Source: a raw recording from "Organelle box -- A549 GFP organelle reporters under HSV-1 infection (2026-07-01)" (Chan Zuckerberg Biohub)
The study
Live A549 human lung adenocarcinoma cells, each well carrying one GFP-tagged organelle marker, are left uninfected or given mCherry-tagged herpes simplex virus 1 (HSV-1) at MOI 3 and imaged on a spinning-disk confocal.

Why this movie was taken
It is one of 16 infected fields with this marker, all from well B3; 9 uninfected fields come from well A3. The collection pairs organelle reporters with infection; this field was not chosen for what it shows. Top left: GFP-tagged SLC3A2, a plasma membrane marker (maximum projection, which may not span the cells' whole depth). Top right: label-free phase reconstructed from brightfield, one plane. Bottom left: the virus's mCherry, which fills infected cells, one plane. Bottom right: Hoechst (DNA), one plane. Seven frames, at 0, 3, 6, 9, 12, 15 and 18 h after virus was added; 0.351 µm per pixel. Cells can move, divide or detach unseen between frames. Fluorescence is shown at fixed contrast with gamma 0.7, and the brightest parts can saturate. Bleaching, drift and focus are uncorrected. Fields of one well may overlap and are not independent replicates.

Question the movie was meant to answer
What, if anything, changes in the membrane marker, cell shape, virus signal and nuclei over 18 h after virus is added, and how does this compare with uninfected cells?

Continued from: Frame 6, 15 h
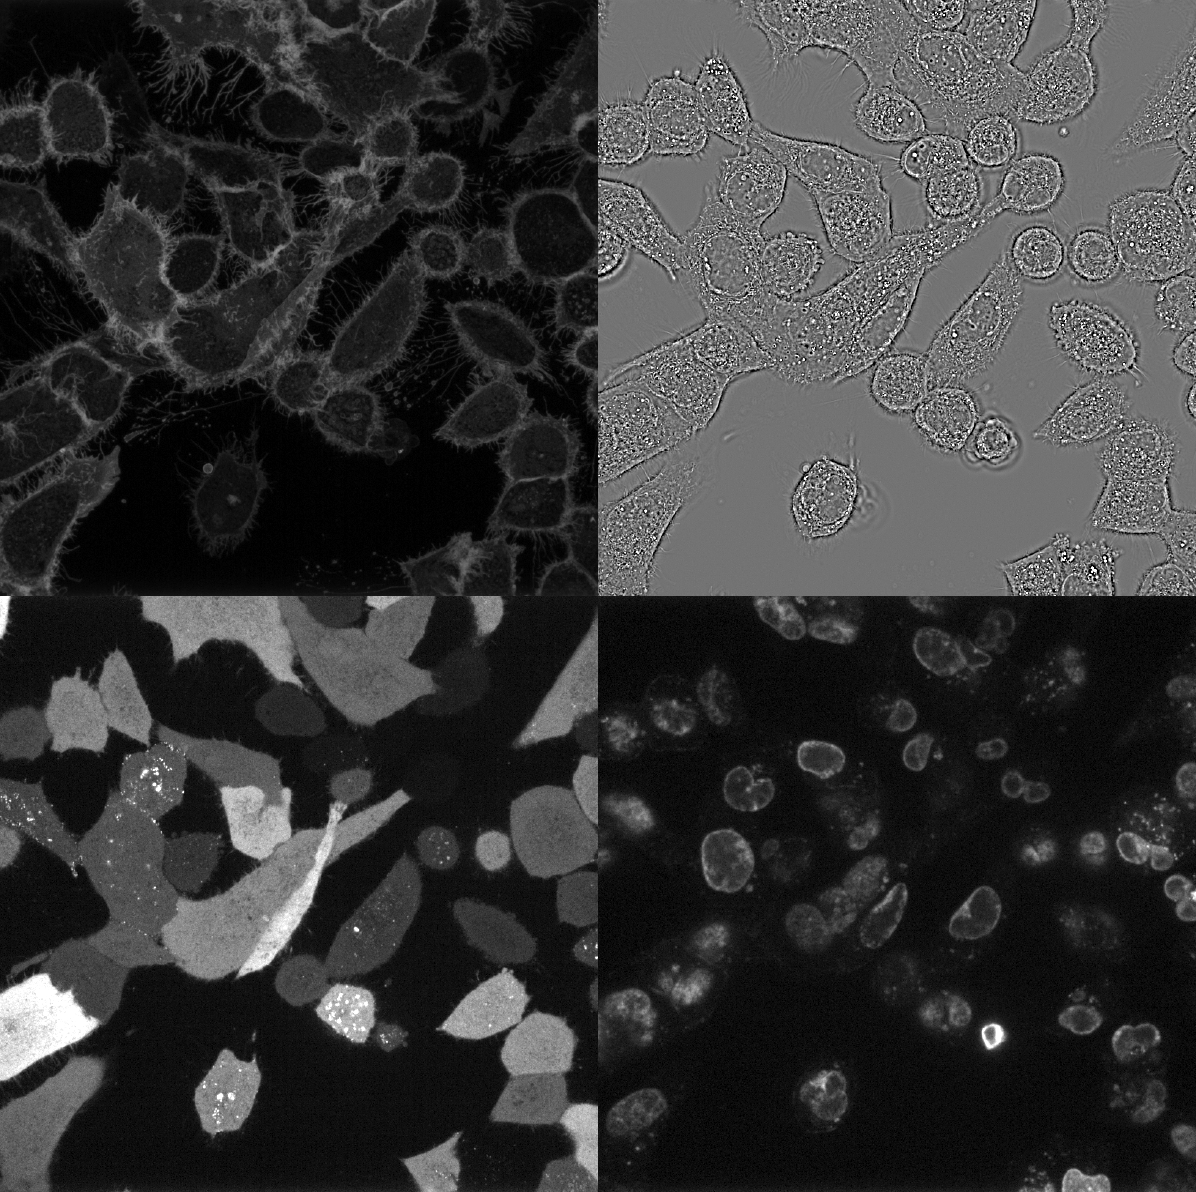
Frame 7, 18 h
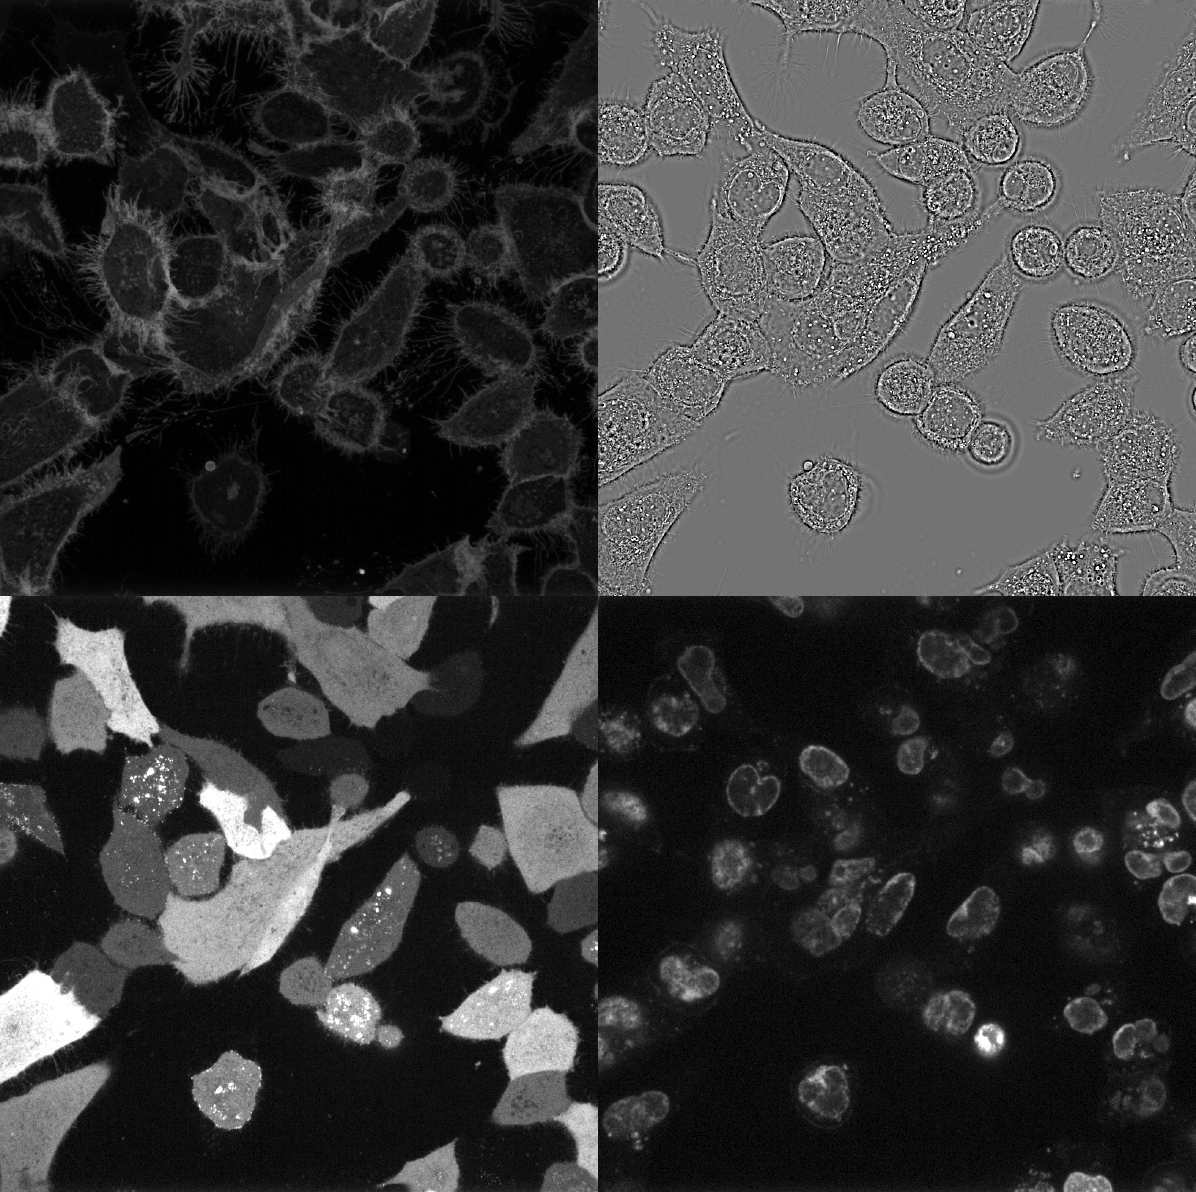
Viral gene expression continues to build, but unevenly. mCherry rises strongly in the cell tucked under the arched central neighbour, in an elongated cell at the upper left and in several late starters, yet stays on a plateau in the earliest-lit pair. The narrow central cell dims by roughly a fifth while its large neighbour brightens by about half. Limited fusion could share mCherry this way, but a boundary remains, so thickness, focus or the neighbour's own expression may explain it.

Shape still varies among infected cells. The large left-central cell contracts into an oval within a dense fringe of SLC3A2-positive fibres, while a cell at the right flattens as its mCherry rises. A top cell withdraws, stranding a star of fibres. SLC3A2 per unit of cell area is down to about a quarter of its starting level, whereas three uninfected fields end between 16% lower and 25% higher. Bleaching is therefore a poor explanation; reduced supply, removal from the surface or membrane left on the substrate are more likely.

mCherry puncta multiply in the central spindle and a compact cell left of centre, probably as aggregates or lysosomal cargo.

The supposedly dying body is now smooth and round, with diffuse mCherry and a broader, textured nucleus. This makes its own infection likelier than shed material and weakens my inference of steady death. Uninfected cells at this age form a near-continuous, SLC3A2-rich sheet with evenly textured nuclei, so contraction, marker loss and chromatin rims go with the infected well.

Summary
HSV-1 must express its genes in the host nucleus before mCherry can accumulate, while SLC3A2 follows the cells' surface membrane. At 0 h the cells form a nearly confluent sheet without viral signal. By 3 h some cells narrow or round and nuclear Hoechst dims. By 6 h contacts have opened widely and SLC3A2-positive retraction fibres fringe most cells, though mCherry is clear in only three and faint in a few others. By 9 h most cells express it, at very different levels, and cell cover has fallen from about 85% to 68% of the field, where it stays. Expression rises through 12 and 15 h, reaching nearly every cell, while the earliest-lit pair plateaus. From 9 h, Hoechst increasingly lines the rims of dim nuclear interiors, probably because replication compartments displace host chromatin (as in PMC6832731), although some nuclei keep texture. Shapes diverge: some cells become compact or spindle-like, others stay broad or spread again. One dying body disappears by 15 h, but at 18 h most cells remain attached with SLC3A2 outlines, so viral gene expression proceeds without wholesale loss of the layer. Release of progeny is not reported here.

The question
Viral mCherry is absent at 0 and 3 h, faint at 6 h, widespread by 9 h, and strong but uneven by 15–18 h. Three uninfected fields do the opposite of this one: cells spread and close gaps (cover rises in each, from 55–90% to 85–100%), nuclei become more numerous, mCherry stays at background, and chromatin stays evenly textured. Two sister infected fields repeat the contraction, the SLC3A2 loss and, more strongly, the chromatin rims. SLC3A2 per unit of cell area falls by about 75% here and by about half in the sister fields, but ends between 16% lower and 25% higher in the uninfected ones. Nuclear Hoechst more than halves by 6 h here and stays within about 10% of its start in the uninfected fields, so bleaching or imaging stress alone does not explain either loss. The early retraction therefore goes with the infected well. Because each condition is one well, and the control is not stated to have received a mock inoculum, the movie cannot separate viral gene products from entry, inoculum or neighbour signals. Nor can it say whether SLC3A2 is made less, removed or left on the substrate.

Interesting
1. Contraction precedes detectable mCherry in many cells, including some that light only at 15 h, and it is absent from uninfected fields. The isolated lower-gap cell had also lost over a third of its SLC3A2 by 3 h, before any signal. Early viral proteins, virus entry or signals from neighbours could drive it. The order is clear, the trigger uncertain. UV-inactivated virus, an immediate-early reporter and mock inoculum would separate these.

2. Between 15 and 18 h the narrow central cell dims while its large neighbour brightens, bringing their mCherry levels closer. This could mean limited fusion with cytoplasmic sharing, but a visible boundary and single-plane imaging leave me with low confidence. Faster z-stacks and photoactivation in one cell would test exchange.

3. A shrunken, intensely Hoechst-bright body that blebs from 6 to 12 h has a hollow, ring-like nucleus at 15 h, and is smooth, round and mCherry-positive with a broader nucleus at 18 h. It may have stopped blebbing and supported infection, or may have swollen after death and taken up neighbouring material. The change is clear, recovery doubtful. Caspase and membrane-integrity dyes, with frequent z-stacks, would distinguish these.

